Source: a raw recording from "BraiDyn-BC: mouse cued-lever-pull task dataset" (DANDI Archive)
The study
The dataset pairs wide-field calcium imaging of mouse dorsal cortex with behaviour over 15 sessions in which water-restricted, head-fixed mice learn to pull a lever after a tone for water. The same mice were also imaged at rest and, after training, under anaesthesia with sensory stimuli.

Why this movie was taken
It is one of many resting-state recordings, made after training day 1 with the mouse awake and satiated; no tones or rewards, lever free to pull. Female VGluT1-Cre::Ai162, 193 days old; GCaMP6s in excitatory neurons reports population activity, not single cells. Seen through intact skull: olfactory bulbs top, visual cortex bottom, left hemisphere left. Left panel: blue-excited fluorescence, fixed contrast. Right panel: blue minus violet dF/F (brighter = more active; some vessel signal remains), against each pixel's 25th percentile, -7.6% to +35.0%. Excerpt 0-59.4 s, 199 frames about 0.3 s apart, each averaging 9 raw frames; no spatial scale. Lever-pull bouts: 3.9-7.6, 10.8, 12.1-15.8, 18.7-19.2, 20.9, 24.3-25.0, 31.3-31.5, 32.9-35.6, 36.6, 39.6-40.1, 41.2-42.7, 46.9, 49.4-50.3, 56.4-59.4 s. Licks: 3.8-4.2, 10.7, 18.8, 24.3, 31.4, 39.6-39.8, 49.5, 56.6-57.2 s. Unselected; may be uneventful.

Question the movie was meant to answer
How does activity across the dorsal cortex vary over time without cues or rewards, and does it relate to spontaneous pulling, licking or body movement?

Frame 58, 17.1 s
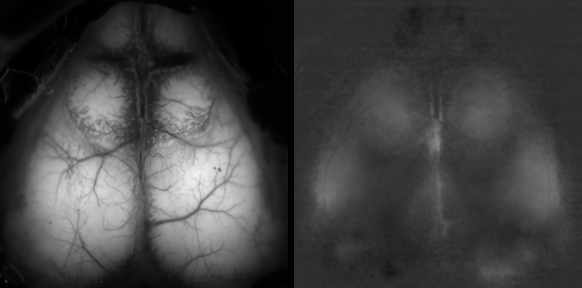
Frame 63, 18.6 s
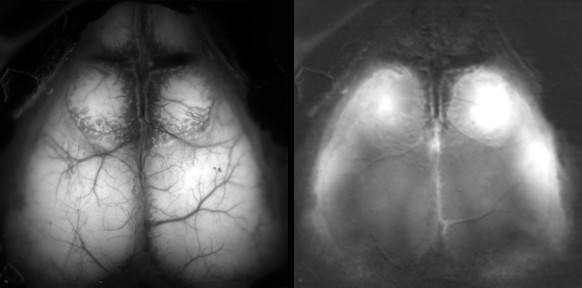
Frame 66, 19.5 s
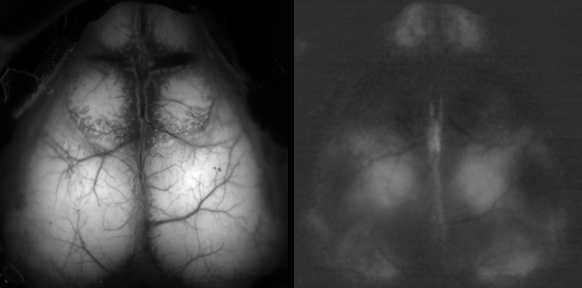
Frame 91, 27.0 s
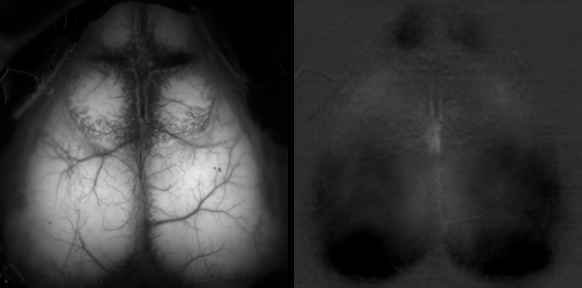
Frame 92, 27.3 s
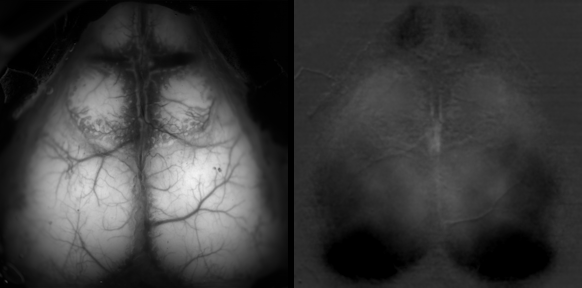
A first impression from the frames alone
Bursts recur every 2.4-3.6 s, and the burst without an action falls on the same schedule. The burst times in the notes (15.6, 18.6, 21.0, 24.0, 27.6, 31.2 s) are spaced 3.0, 2.4, 3.0, 3.6 and 3.6 s apart. A second cluster comes at 45.0, 47.4 and 49.2 s. Pulls fall near the 18.6, 21.0, 24.0 and 31.2 s bursts. The 27.6 s burst has neither pull nor lick but sits about where the next one would be expected. No such burst is noted in the middle of the sustained pulls, when body-sensory cortex dominates. My inference is that a slow internal excitability or arousal cycle opens windows in which the mouse may or may not act, so the actions may ride on the rhythm. The alternatives are a chance sequence, the pacing of the mouse's own action bouts, or a refractory period after each burst. The sample is small, and a smaller 26.4 s frontal rise breaks the regularity.

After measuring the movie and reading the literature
Frontal bursts are real; a schedule is unproven
A resting mouse's frontal cortex fired strong bursts, 10 of 13 at or during a lever pull and 3 with no recorded action, but a one-minute clip shows no steady rhythm, and the brief evenly spaced stretch could be chance, the pacing of the mouse's own actions, or a short-lived rhythm.

First, what could not be tested: the cycle hypothesis needs the full ten-minute recording, more mice, and pupil, face and breathing traces. One minute with 13 bursts, three of them without a recorded action, cannot settle it.

The bursts are real. The mouse, awake and free to pull an unrewarded lever, showed brief bilateral frontal and lateral bursts. Peak detection blind to behaviour recovers all listed times at 13-31% dF/F, also in the uncorrected fluorescence. Ten of 13 fall within 0.6 s of a pull bout or inside one, and 8 of 13 near a pull onset (P=0.012). The 27.6 s burst has no recorded action, but neither do those at 45.0 and 48.3 s. Frontal cortex is quiet inside the long pulls.

A steady schedule is not there. The series leaves out smaller peaks at 17.1 and 26.4 s and stops before an 8.1 s gap. Over the clip, autocorrelation at the proposed period is 0.03 against 0.18-0.47 for a simulated rhythm, and the spectral bump at 3.1 s is ordinary (P=0.55).

A transient one is undecided. In the reader's window the autocorrelation is 0.24 (P=0.17), in a test with little power. The best 18 s window, at 20.7-38.7 s, reaches 0.52 (scan-corrected P=0.018, one of six movies). The even run of five intervals has P=0.02-0.06 at two thresholds and 0.17 once the choice of threshold is allowed for. These measures speak against pure chance, though weakly.

The same mouse a day earlier has the same kind of bursts, 11 of 14 at pulls and 3 without. Its even run of eight intervals exists only at the lowest threshold; at 1.5-2 SD it is three. An anaesthetised mouse without actions gives similar low-threshold spacing. No awake movie has a whole-clip rhythm near 3 s.

The best reading is ordinary: bursts accompany irregular action starts, with a minimum gap between them. What causes the 3 of 13 without recorded action is untested. I discarded image shifts as a movement trace because activity itself can bias the authors' registration. Averaging to 0.3 s quantises the intervals and hides true burst width, and a one-minute excerpt makes runs easy to find; neither created the bursts.

The nearest paper opened, PMC9671502, already reports pulls favouring phases of slow 0.2-0.6 Hz cortical activity, and warns that repeated pulls can create it. In the passages read, the source paper reports resting pull rates, not burst timing.

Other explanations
1. Internal excitability cycle, perhaps transient, that opens windows for action (first reader): about 10%. For: the local measures listed above. Against: flat whole-clip autocorrelation, pulls without a preferred delay, only three bursts without action and no common spacing among them. The decisive tests (full recording, phase-locking of pulls, pupil and respiration) cannot be run here.
2. Pacing by the mouse's own action bouts: about 15% as the main source of the local regularity; its share of burst timing is already in the best explanation. Against: pull onsets are no more regular (CV 0.56) and 3 of 13 bursts lack a recorded action.
3. Refractory spacing: compatible. Frontal signal undershoots to about -5% after some large bursts, and refractory surrogates match the interval CV at 1-2 SD (P(CV<=observed) 0.06-0.74). Not separable from chance here.
4. Epileptiform GCaMP events: about 4%. For: >10% dF/F, frontal, 0.2 per s, largest in this mouse; PMC5604087 gives 0.1-0.5 Hz, 0.5-1 s refractory period and periodic spacing. Against: maps vary (pairwise r -0.34 to 0.83), bursts lock to pulls and licks, and the source paper reports none. Averaging to 0.3 s hides true widths (measured 0.5-0.8 s for all but one).
5. Motion or blood-flow artefact as the source of the bursts: about 1%. Residual shifts are below 0.2 px.

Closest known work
Nearest: PMC9671502 (opened). Wide-field calcium imaging; mice are biased to start self-initiated lever pulls at particular phases of slow cortical activity, with power peaks at 0.2-0.6 Hz, covering this spacing. It differs in using rewarded pulls and many averaged trials, and warns that repeated recent pulls can create such oscillations. Left as new: only the question of bursts without action on the same schedule, which is not established here.
PMC13738511 / PMC13746218 (opened, abstract only): phase of a resting rotational mode predicts whether a cue leads to a lever pull. Same gating idea, but cue-evoked; dataset not stated in the abstract.
PMC5604087 (opened): epileptiform events in GCaMP6 lines; similar size and rate, but very brief and stereotyped.
PMC13326863 (opened): spontaneous whisker and whole-body twitches with pupil dilation in still mice; a candidate for bursts without recorded action, but recorded in auditory cortex.
PMC12307678 (opened): pull-aligned activity in the task.

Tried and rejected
Hidden movement from image shifts: 27.6 s has the largest upward residual shift of the clip (0.185 px; 18.6 s with a pull, 0.178). My estimator itself is not biased by brightness (simulated SD 0.004 px), but the authors registered blue frames rigidly to the mean blue image, and the bias an activity map could put into an unnormalised registration tracks the shift at r=-0.89, and -0.90 on day 0. The shift is also weakly related to the load cell (Spearman 0.24, P=0.19), although pulls do coincide with larger shifts (P=0.037). Not used as evidence of movement. One line of a check failed and gave no result. Load-cell means around 27.6 s (0.6, 0.7) are low but 2 s long, so a brief twitch is not excluded. 
Other regularities not accepted as repeats: rec_16130914 at 2 SD, CV 0.18 around 7.3 s (another period, seven peaks); anaesthetised rec_16130675 at 1 SD, CV 0.29 around 3.3 s, much like day 0 at 1 SD (CV 0.30, 3.4 s), which suggests low-threshold peak picking gives even spacing without any action. Anaesthetised rec_16130833: autocorrelation P=0.01 at 2.1-3.9 s, spectrum P=0.05, but its trace shows broad multi-second waves with no local peak there.
My first draft called 15.6 s action-free, called 27.6 s the only burst with symmetrical gaps, and gave over 3 s without a pull around it; these were wrong and are corrected.

